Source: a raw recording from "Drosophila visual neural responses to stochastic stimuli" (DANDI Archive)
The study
The authors changed ion channel expression in single cell types of the fly motion-detection circuit and imaged neurons in the optic lobe of living flies during visual stimulation, to ask how the timing of input neurons relates to the speed tuning of motion detection. Mi1 is an excitatory medulla input to the direction-selective T4 cells (light edges).

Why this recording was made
It is one of many, from control flies and flies with different manipulations in Mi1, collected to compare Mi1 responses. This female fly carries RNAi against the potassium channel slowpoke in Mi1. Two-photon imaging (930 nm excitation), one panel: GCaMP6f fluorescence in Mi1, brighter when calcium rises. The clip is an excerpt (raw frames 7241-8020 of 11576), 4 raw frames averaged per movie frame, about 0.31 s apart, 0 to 59.69 s, assuming the stated 13 Hz rate (the series header says 3 Hz, taken to be an error). What was shown to the fly during the clip is not stored. Frames appear already motion-corrected, so black margins and jumps may occur; stripes or uniform flicker are probably stray stimulus light. 1 px smoothing, fixed contrast, enlarged 2x, no bleaching correction; scale not recorded. The clip was not chosen for its content and may be uneventful.

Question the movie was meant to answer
Does GCaMP6f fluorescence in these Mi1 neurons change over the minute, and if so where, when and how fast?

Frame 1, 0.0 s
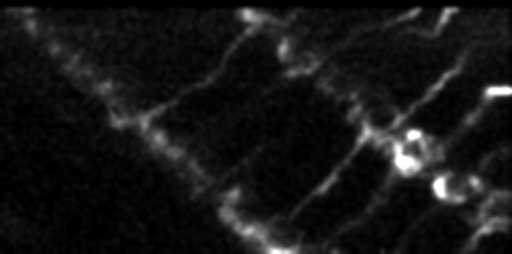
Mi1 neurons are columnar cells that carry light-increment signals through the fly's medulla. From other work, L1 inhibits Mi1, so a local brightening releases that inhibition and depolarises it (PMC6079023). Calcium then enters, and Mi1 releases acetylcholine onto T4 dendrites in layer M10 (PMC5435463). Each Mi1 sends one neurite across the layers and branches mainly in M1, M5 and M9/10. That architecture shows here: two roughly parallel bands of arbors are joined by thin neurites crossing between them. The band containing the ring-like profiles is probably M5, and the outer band M1 or M9/10, though one plane cannot settle which.

Slowpoke is a BK-type potassium channel opened by calcium and depolarisation, so losing it might weaken repolarisation and alter how long each response lasts. The recording probes those response dynamics, although at about 0.3 s per frame fast kinetics will be blurred.

At the start, calcium-dependent fluorescence is uneven: two ring-like arbor profiles are near saturation, while most neighbouring arbors and neurites are dim. These columns may hold more calcium, but more GCaMP6f or a better-centred optical section could look the same. A short bright process at the edge of the field joins a faint neurite leading back to the upper ring, so it probably belongs to that cell, although registration may distort its flat shape. One frame cannot show whether any cell is responding.

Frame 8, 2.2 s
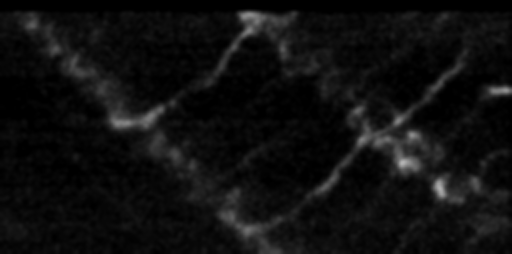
The two columns with ring-like arbors lose half or more of their GCaMP6f signal over about 2 s, so higher indicator expression alone cannot explain their earlier brightness. The lower ring drops in two steps, by 0.6 s and again between 1.5 and 1.8 s, whereas the upper one stays near saturation until 0.9 s and then declines steadily. Falling calcium could produce this: as Mi1 repolarises, calcium entry slows and pumps clear the ion, while the indicator reports the decline with its own lag.

Focus change is a serious rival. The process at the edge fades with the rings, while the neurite crossing beside the upper ring brightens towards 1.5 s and becomes traceable all the way to the opposite band, as if a slightly different plane had come into view.

Nearly all arbors then dim together between 1.5 and 2.2 s, just after uniform stray light in the dark gaps, raised at 0.6–1.2 s, has dropped. If that light comes from the stimulus, ON-driven Mi1 cells would lose drive at this moment, though brain movement remains possible. These decays therefore cannot yet be read as an effect of slowpoke loss.

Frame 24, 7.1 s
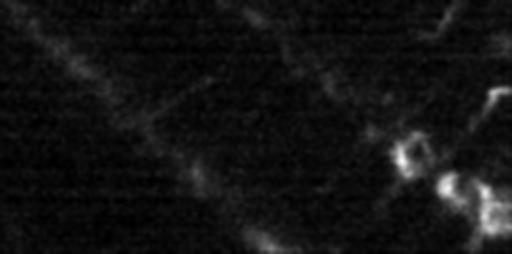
Mi1 columns across the field probably respond together for a moment, then most fall quiet while a small neighbouring group becomes active. At 3.1 s arbors in both bands brighten within one frame, the far column's arbor more than doubling, as stray light between the cells peaks. The arbors gain far more than the gaps, so calcium entry driven by a light increment is likely. Different neurites and a fuller upper ring at 3.7 s show that the plane also shifts.

By 4.6 s nearly everything has faded, as the uniform flicker of stray light gives way to stripes, probably a change of stimulus. Two lower arbors in the ring-bearing band begin to brighten by 6.2 s while the upper ring is still dim, and by 7.1 s all three are bright. The bent neurite beside them and an arbor patch in the opposite band also brighten, the patch roughly where the upper ring's neurite would arrive, as expected if calcium rises across one cell's layers. Other columns stay dim and the outlines hold, which argues against uniform stray light or refocusing and fits local excitation under the new stimulus.

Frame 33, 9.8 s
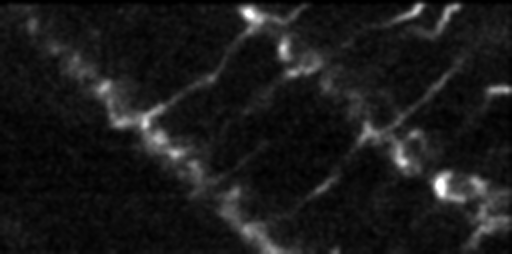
Many Mi1 columns probably gain calcium together at the end of this interval, as the stimulus light changes. The ring-bearing trio quietens first: the upper ring and lowest arbor dim mostly between 7.1 and 7.7 s, recover slightly at 8.3 s and fade again to 9.2 s, while the lower ring declines less, so the trio does not decay as one unit.

The stray-light stripes stop at 9.5 s and uniform flicker returns. By 9.8 s a column away from the rings has roughly tripled its signal in both bands, with its connecting neurite, as expected if depolarisation spreads through one cell and admits calcium in several layers. Other columns and the neurite beside the upper ring brighten too, and the lower ring returns to near saturation, but the lowest arbor stays well below its peak.

Dark gaps between arbors stay dark, so stray light itself does not make the signal. Outlines hardly move between 9.2 and 9.8 s, favouring calcium over refocusing, although sharper neurites suggest focus helps. A shared light increment is the likely drive for these ON cells. Without a matched control response, slowpoke's role remains unknown.

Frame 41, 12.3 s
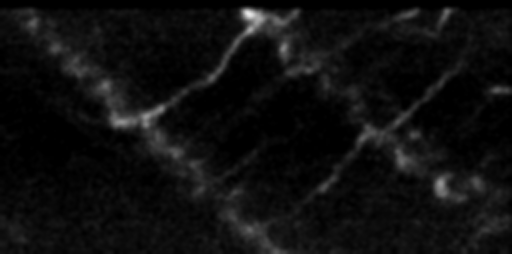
Calcium probably declines in the lower ring's column while the column recruited away from the rings stays active under the continuing flicker. The lower ring remains bright until 10.8 s apart from a brief dip, then weakens to well under its starting level by 12.3 s without losing its outline, so refocusing alone is a poor explanation. Clipping may hide an earlier onset. A decline over 1.5 s or more is slower than GCaMP6f alone would usually impose, so calcium entry probably tapers off rather than stopping abruptly.

The recruited column's connecting neurite is brighter from 10.8 to 12.0 s than at 9.8 s, and is only back to that level at 12.3 s, so the columns do not share one time course. Its sharper outline may partly reflect focus, since the brain shifts slightly from 10.2 s.

The upper ring and the neurites beyond the ring-bearing band flicker: they dip at 10.5 and 11.1 s, partly return by 11.4–12.0 s, then fade. Stray light is low at 11.1 and 12.3 s too, so part of this may be the cells following the stimulus rather than a plane shift. Slow decay would fit slowpoke loss, but cannot be attributed to it here.

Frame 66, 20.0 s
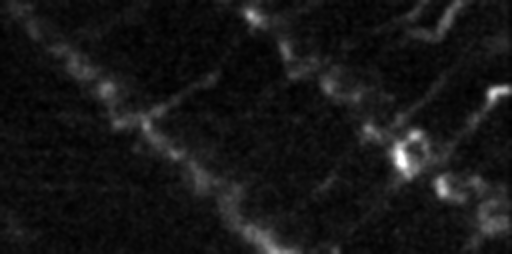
Most Mi1 columns fall quiet as the flickering light stops, while the ring-bearing columns become active in turn. The brain shifts by 13.5 s, but the far column keeps responding at 13.8–14.2 s. It then loses more than half of its signal by 14.8 s, just as stray-light stripes replace the flicker, so lost visual drive is a likely cause.

The upper ring's column waxes and wanes rather than climbing steadily. It brightens to 15.4–15.7 s, falls back by 16.6–18.5 s, then rises again at 18.8 s and is near saturation by 20.0 s. The bent neurite's bright end varies with it, as expected if both belong to one cell.

The lowest arbor follows a separate course: it roughly triples between 15.7 and 16.9 s, holds for over 2 s, then dims by 20.0 s while the upper ring stays bright. Its outline barely changes, and opposite changes in nearby columns argue against a common light or expression effect. It also brightened during the earlier stripes, so it may be driven by what is shown then.

By 20.0 s the stripes have gone and other columns begin to return. Whether weaker BK repolarisation prolongs any of these signals cannot be judged.

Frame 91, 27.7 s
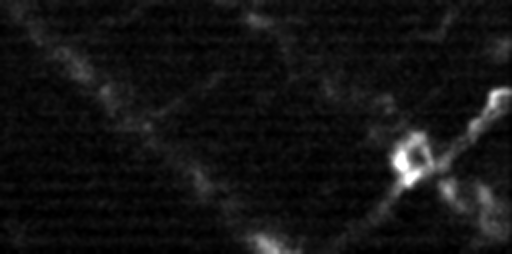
Mi1 columns away from the rings respond through another spell of flickering light, then fall quiet as it ends. The far column's arbor nearly doubles between 20.0 and 20.3 s, before the plane moves, so calcium entry is likely. The crossing neurite follows by 20.9 s, and from then the upper ring fades as a plane shift carries it out, so its low signal need not mean low calcium.

Both long neurites hold until about 23.1 s, dip at 23.7–24.0 s and partly rebound by 24.6 s with outlines kept. Their lasting fall comes at 24.6–25.5 s, as stripes return. Calcium entry probably slows when the flicker ends, although the brain moves back from 25.2 s. The lower ring stays bright through the first dip, so the columns are not uniform.

From 25.8 s, with the ring's plane already in view, all three ring-bearing arbors brighten to 26.8 s. The lowest arbor and lower ring then fall back within a second, while the upper ring stays near saturation. By 27.7 s neurite segments run from both sides of it, supporting the bent neurite's assignment to that cell. Such a difference suggests separate calcium time courses. Slowpoke's contribution cannot be separated here.

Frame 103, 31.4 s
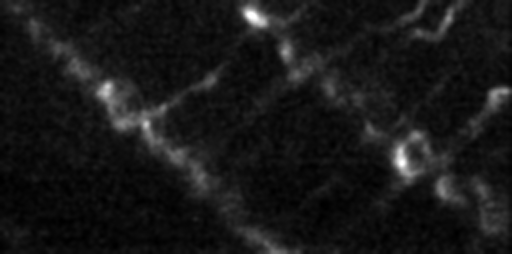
Mi1 columns away from the rings probably gain calcium as stripes give way to flickering light, while the upper ring's column declines. Until 29.5 s that column holds a high, nearly steady signal with its neurite in view on both sides.

The stripes disappear at 29.5 s, with a flash of stray light. By 29.8 s the far arbor in the ring-bearing band has almost doubled, while the ring and its bent neurite are still sharp, so refocusing is a weak explanation. The far arbor dims again by 30.5 s, after the light has dropped at 30.2 s, and recovers from 30.8 s to near saturation at 31.4 s, with outer-band arbors strengthening too. This stop-start course is what a light-driven ON cell would show. The same columns brightened when flicker began near 9.5 and 20 s, which makes a stimulus response likely.

The upper ring keeps its outline through 30.8 s as it weakens, so calcium there may be falling, but its neurites blur by 31.1 s, implicating focus as well. A neighbouring crossing neurite, visible from 29.8 to 30.2 s, soon fades. Slowpoke's contribution is still untested.

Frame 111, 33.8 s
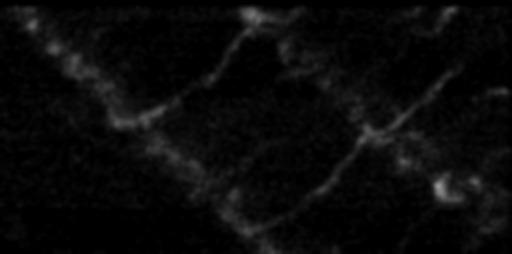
A brief brightening across several Mi1 columns gives way to a calcium decline and then brain movement. By 31.7 s the upper ring, its bent neurite, the far arbor and arbors in both bands are bright together while gaps stay dark, so shared calcium entry under the flickering light is likely. The lower ring dims, however, so the columns are not uniform or focus also shifted.

Most of these structures have dropped by 32.3 s, and from 32.6 s a dark margin shows that the brain has moved. The upper ring fades into a fragmentary profile while the neurite beside it brightens to 33.5 s and is traceable to the outer band by 33.8 s. That exchange means the ring's loss cannot measure calcium clearance, or slowpoke's effect on it.

The far column is more informative: its arbor loses more than half of its signal from 31.7 to 32.9 s, and its neurite keeps dimming to 33.8 s with its outline kept, probably as calcium falls. The flicker has not yet ended, so this response is not simply sustained by it. The lower ring strengthens to 33.2 s, then weakens. The general dimness at 33.8 s coincides with very little stray light.

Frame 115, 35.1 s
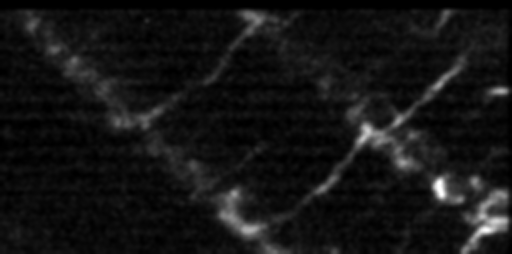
Calcium probably rises in a local group of Mi1 columns, while the far column stays out of it. The lower ring dims until 34.5 s and the crossing neurite beside the upper ring stays weak. The lowest arbor and the upper ring's fragmentary profile then strengthen by 34.8 s, and the lower ring nears saturation by 35.1 s. The crossing neurite brightens on both sides of the ring-bearing band, as does the outer-band arbor where it ends, as expected if depolarisation spreads through one cell and admits calcium in several layers. A rise over roughly 0.6 s is fast enough to be a stimulus response, but too coarsely sampled to time.

The far column's neurite keeps its outline without brightening, arguing against a common light effect. Stray-light stripes return at 34.5 s, as the rise begins. The lowest arbor also brightened during each earlier spell of stripes, so whatever is shown then probably drives this group. Focus may contribute: the crossing neurite's outer end drops out at 34.5 s, and the lowest arbor and its neurite come into view as they brighten, although the brain's sideways position is steady from 34.8 s. Slowpoke's effect would show in the decay, still to come.

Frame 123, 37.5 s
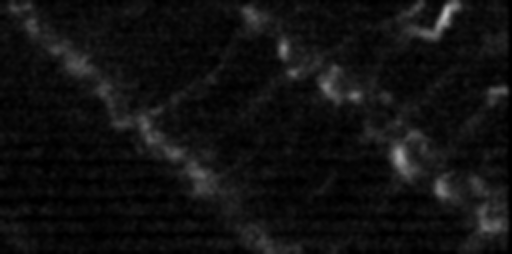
Calcium probably falls in the crossing neurite's Mi1 column, while the lower ring and lowest arbor stay active for longer. The crossing neurite loses about half of its remaining signal between 35.4 and 36.0 s, levels off by 36.3–36.6 s and keeps its outline, and the outer-band arbor where it ends fades too. As this Mi1 repolarises, calcium entry would slow and the ion would be cleared. A half-fall of about 0.7 s from the peak is only somewhat longer than GCaMP6f itself would impose, so this decay, the one I was waiting for, shows no obvious prolongation. Without a control, it says little about slowpoke.

The far column's arbors dim as well, so a small focus change may contribute, although the brain's sideways position stays steady to 36.9 s. The lower ring, however, is near saturation again at 36.3–36.6 s after a brief dip, and the lowest arbor peaks at 36.9 s, so the columns do not share one decline.

From 37.2 s a plane shift takes over: new arbors appear between the far column and the upper ring, whose fuller profile and bent neurite return by 37.5 s, while the crossing neurite and lowest arbor drop out. The lower ring's late dimming therefore cannot be read as falling calcium.

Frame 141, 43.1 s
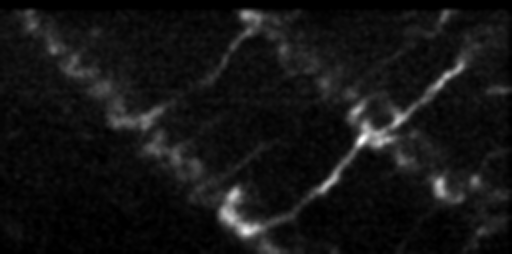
Mi1 columns away from the rings probably take up calcium again once the stripes stop, first the far column and then the crossing neurite's. The upper ring's column brightens first, from 37.8 s, with the lowest arbors, then fades and blurs by 40.3 s. Its single-frame return at 41.2 s suggests that focus caused part of this dip.

Stripes end by 39.7 s, and in that frame the far column's arbor more than doubles and its outer-band corner brightens, before the brain moves. This column has done so at each earlier return of the flicker, so a stimulus response is likely.

By 42.2 s the crossing neurite has replaced the ring, and a dark margin confirms that the brain moved. From 42.2 to 43.1 s, however, this neurite and its arbors in both bands brighten along largely unchanged outlines, while the far column's neurite does not. Calcium entering several layers of one depolarised cell would produce this, although a better-centred plane could add to it, since another part of its looping arbor appears too. The neurite runs through the ring-bearing band and beyond, supporting M5. The brain settles into this plane within a few seconds of the flicker starting, as before. Slowpoke's effect remains unresolved.

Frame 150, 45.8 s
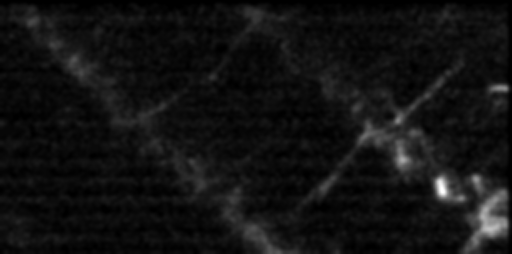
Calcium probably rises together in the crossing neurite's Mi1 column and the far column, then falls in both as the flickering light ends, while columns near the lowest arbor become active. By 43.7 s both neurites and their arbors in the two bands are brighter, and they hold this until 44.3 s, so the far column now joins. Its arbors halve by 44.9 s, and the crossing neurite has lost about half by 45.2–45.5 s with its outline kept, as expected if calcium entry slows after a shared excitation ends.

The lower ring does the opposite: it jumps to near saturation at 44.9 s, then subsides. The lowest arbor strengthens through 45.5–45.8 s, so a common loss of light is unlikely. Focus probably adds to the end of the fall, since the crossing neurite's outer end and looping arbor drop out by 45.8 s, when the brain starts to move back.

Stripes return at 44.6 s, as the decline begins and as the ring-bearing columns take over. The far column also fell quiet at each earlier switch near 4, 14 and 25 s, so loss of the flickering stimulus probably ends the response. The crossing neurite takes about 1 s to halve, against 0.7 s after 35.1 s, a difference of about one frame that cannot be assigned to slowpoke.

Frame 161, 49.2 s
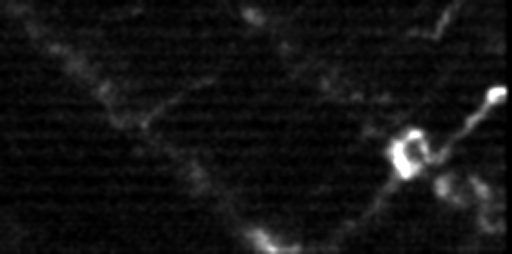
Calcium probably rises through the upper ring's Mi1 column, after a plane shift first brings that cell back into view. The crossing neurite fades at 46.5 s and is almost gone by 47.1 s, while a dim, fuller ring takes its place, so this exchange says little about calcium. From 47.4 s, however, the ring keeps its outline as it brightens, more than doubling by 48.3 s, when parts of it saturate, and staying there to 49.2 s. The bent neurite with its terminal swelling, the process on the ring's other side and an outer-band arbor near that process's path brighten over the same period, as expected if one depolarised cell admits calcium in several layers.

The lower ring peaks at 48.0 s and then dims, and the lowest arbor, brightest at 46.5 s, fades too, so excitation is probably not shared by all columns. All of this happens while stripes are present, when the columns away from the rings are quiet. The bent neurite sharpens between 48.6 and 49.2 s, so better focus may add to the late brightness. Whether slowpoke loss prolongs this response cannot be judged before it decays.

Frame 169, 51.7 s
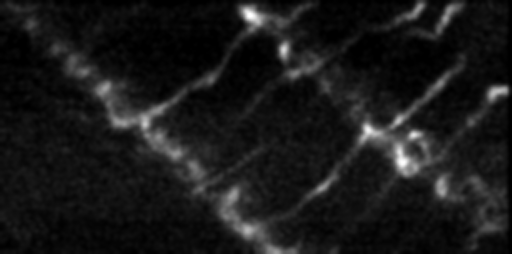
Mi1 columns away from the rings respond as the flickering light returns, before a plane shift carries the upper ring's cell out of focus. The stripes vanish at 49.5 s. The far column's arbor brightens from 49.8 s, weakens slightly at 50.5 s, and climbs to 51.1 s, while the ring is still sharp, so calcium entry there is likely. This is the far column's usual response to the start of flicker.

The ring and its bent neurite weaken a little at 50.2–50.5 s and recover sharply at 50.8 s. Stray light is lowest in exactly those two frames and returns at 50.8 s, when almost every arbor brightens more than the gaps do. The dip is therefore more likely to follow the stimulus than a focus change, and high calcium in the ring's cell probably lasts until at least 51.1 s. Its later fall coincides with the exchange of planes and cannot show the decay I was waiting for.

The crossing neurite is only in fragments at 51.4 s but spans both bands at 51.7 s, mostly by refocusing, although a bright pulse of light in that frame may add calcium. The far neurite's inner segment, already outlined at 51.4 s, brightens with its arbors.

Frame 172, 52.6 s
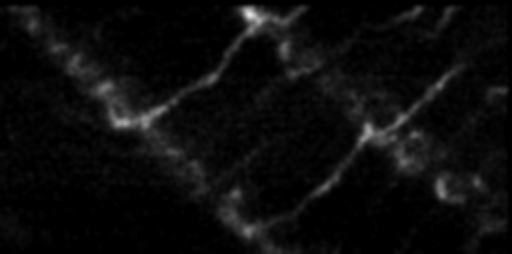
Calcium probably falls across several Mi1 columns while the far column holds most of its signal, although the plane shift is still finishing. The upper ring fades most steeply from 51.7 to 52.0 s and is faint by 52.6 s. Its bent neurite largely disappears at 52.0 s and the terminal swelling follows by 52.6 s, as expected if one cell both clears calcium and leaves the plane. That overlap again prevents the ring's decline from testing slowpoke.

The crossing neurite gives a cleaner clue: it dims modestly through the ring-bearing band while its outer segment stays continuous, so calcium entry there is probably slowing. Its earlier brightening may therefore have been mostly refocusing, or a brief response. Neighbouring thin neurites and intervening arbors fade too.

The gaps darken strongly, from a bright pulse at 51.7 s to almost no stray light at 52.6 s. Less scattered light contributes, but if it comes from the stimulus, these ON cells are also losing drive, which would produce the same fading. The far neurite and its outer-band corner stay bright, and the lower ring dims only moderately, which argues against a uniform loss of light.

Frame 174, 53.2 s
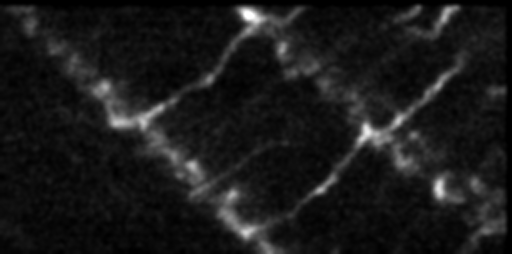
The crossing neurite's Mi1 column and the outer-band arbors between it and the far column probably regain calcium as the stimulus light brightens again. Stray light in the gaps returns at 52.9 s after the near-dark frame at 52.6 s. The arbors strengthen from 52.9 s and stand out clearly by 53.2 s. The crossing neurite changes modestly at first, then brightens by 53.2 s with its arbors in both bands, along an unchanged outline. This fits calcium entering several layers of one depolarised cell shortly after a light increment, and suggests that the decline described at 52.6 s was brief.

Scattered light itself adds to every structure, but the arbors gain more than the gaps do and keep rising when the gaps hardly change. The brain's sideways position is steady, yet focus may change a little: a thin neurite between the two columns becomes traceable into the outer band, and beyond the ring-bearing band one neurite brightens as a neighbouring long process fades. The upper ring stays fragmentary, so its dimness still cannot measure calcium clearance or slowpoke's effect.

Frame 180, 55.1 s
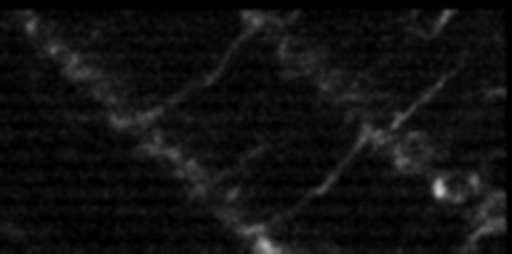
Calcium probably falls in the far and crossing neurites' Mi1 columns and in the outer-band arbors between them, after a brief peak. These arbors and the far column's outer-band corner are brightest at 53.5 s, while the gaps darken again, so scattered light does not explain that peak. A one-frame lag behind the brighter light at 53.2 s is what calcium entry would give. Both columns then drop by 53.8 s, after the light has dimmed, and the far arbor partly rebounds at 54.2 s. Both neurites are weak by 55.1 s, still traceable along the same paths. As excitation wanes, calcium entry would slow across all layers of each cell.

The lower ring instead recovers at 54.5 s and then settles above its 53.8 s level, so a uniform loss of light is unlikely. Focus contributes: outer-band arbors blur during the 53.8 s dip, and by 55.1 s the upper ring looks fuller as another outer-band arbor brightens beyond the crossing neurite's end.

Stray-light stripes return at 54.5 s. They do not mark the first drop, but the lasting fall to 55.1 s follows them, as at earlier switches. The uneven decay of about 1.5 s cannot be attributed to slowpoke loss.

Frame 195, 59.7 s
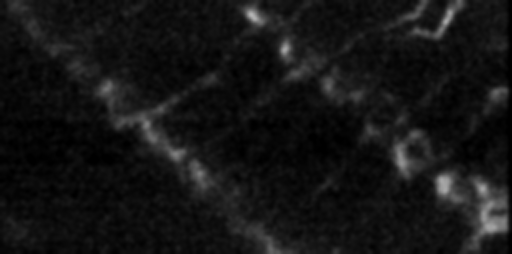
Calcium probably rises and falls in the ring-bearing Mi1 columns during this last spell of stripes, with the far column joining briefly near the end. As the crossing neurite vanishes by 56.0 s with a plane shift, the lowest arbor grows bright, so that exchange says little about calcium. From there the upper ring brightens by 56.6–56.9 s, dips, and peaks at 58.2–58.5 s with the lower ring, the lowest arbor and the bent neurite's terminal swelling. The far arbor and its outer-band corner roughly double at 58.5 s and are fading again by 59.1 s, when all these structures have dimmed with outlines kept. Calcium clearance fits this better than stray light or a wholesale loss of focus.

At 59.7 s, as stripes vanish, outer-band arbors and long processes beyond the ring-bearing band sharpen, so refocusing joins any calcium entry.

Over the minute, Mi1 columns probably followed the stimulus: those away from the rings were active mainly during uniform flicker and quiet during stripes, while the lowest arbor did the reverse. Brain movement followed the same cycle and exaggerated the differences. Without the stimulus record and matched controls, slowpoke's contribution remains unresolved.

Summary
Mi1 neurons carry light-increment signals through single columns of the medulla to T4. From other work, light depolarises them and calcium enters (PMC6079023), while BK channels such as Slowpoke can help repolarise the membrane. Here two arbor bands, joined by thin neurites, show GCaMP6f signals that probably follow the stimulus. Stray light alternates every 5 s between uniform flicker (0–4, 9.5–14, 19.5–24.5, 29.5–34, 39.5–44.5 and 49.5–54 s) and stripes. The far column brightens within about a second of each return of flicker and falls quiet after each switch to stripes; its arbor averages about 2.4 times brighter during flicker. The crossing neurite's column is also brighter then, peaking at 44.0–44.3 s. The lowest arbor does the reverse, brightening during every spell of stripes, while the upper ring's column is brightest at 26–30 and 48–51 s. The brain shifts between at least two planes on the same 10 s cycle, which exaggerates some differences.

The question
Yes: fluorescence clearly changes, in both arbor bands and their connecting neurites, and not equally in all columns. The best evidence for calcium is change along preserved outlines without a plane shift: the far column's rises at 9.5–9.8 and 20.0–20.3 s, the crossing neurite's rise at 34.5–35.1 s and its falls after 35.1 and 44.3 s, and the upper ring's rise at 47.4–48.3 s. During flicker, the far and crossing columns and the lowest arbor also follow frame-to-frame light with a delay of about one frame (0.3 s; correlation 0.4–0.5), whereas the lower ring does not detectably. Scattered light cannot produce that delay. The opposite preferences of the far column and lowest arbor survive when frames with the same brain position are compared. Rises take about 0.3–1 s and falls halve in about 0.7–1 s, with the fastest limited by sampling and the indicator. Clipping hides some peaks. What the stripes represent, and slowpoke's effect, cannot be judged without the stimulus record and matched controls.

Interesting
1. Neighbouring columns prefer different parts of the stimulus cycle: the far column averages about 2.4 times more signal during flicker, the lowest arbor about 2.5 times more during stripes. Different receptive-field positions on a patterned stimulus could explain this, or uneven knockdown. I am confident of the difference, less of its cause. Mapping receptive fields with local flashes, alongside a calcium-insensitive red marker, would test it.

2. The crossing neurite's signal halves in about 0.7 s after 35.1 s and 1.0–1.1 s after 44.3 s. These differ by only about one frame and follow different stimulation, so nothing here shows decay prolonged by BK loss. In a control fly of the same dataset, slow field-wide rises occur even before stray light appears, so slow signals are not specific to the knockdown. Repeated flashes of set duration in both genotypes, with voltage imaging, would test it.

3. The brain moves into the crossing neurite's plane 1–3 s after each return of flicker and back 1–3 s after stripes resume. Stimulus changes might trigger body movements, though an independent rhythm of similar period is possible. I am sure of the shifts, fairly sure of the timing, unsure of the cause. Synchronised stimulus logs, behaviour video and fast volumetric imaging would test it.

4. A faint soma-sized profile and fine fibres lie beyond the outer band when the minute is averaged. If these are Mi1 cell bodies and their fibres, the outer band is probably M1 and the ring-bearing band M5. Confidence is moderate; a neuropil counterstain would settle it.

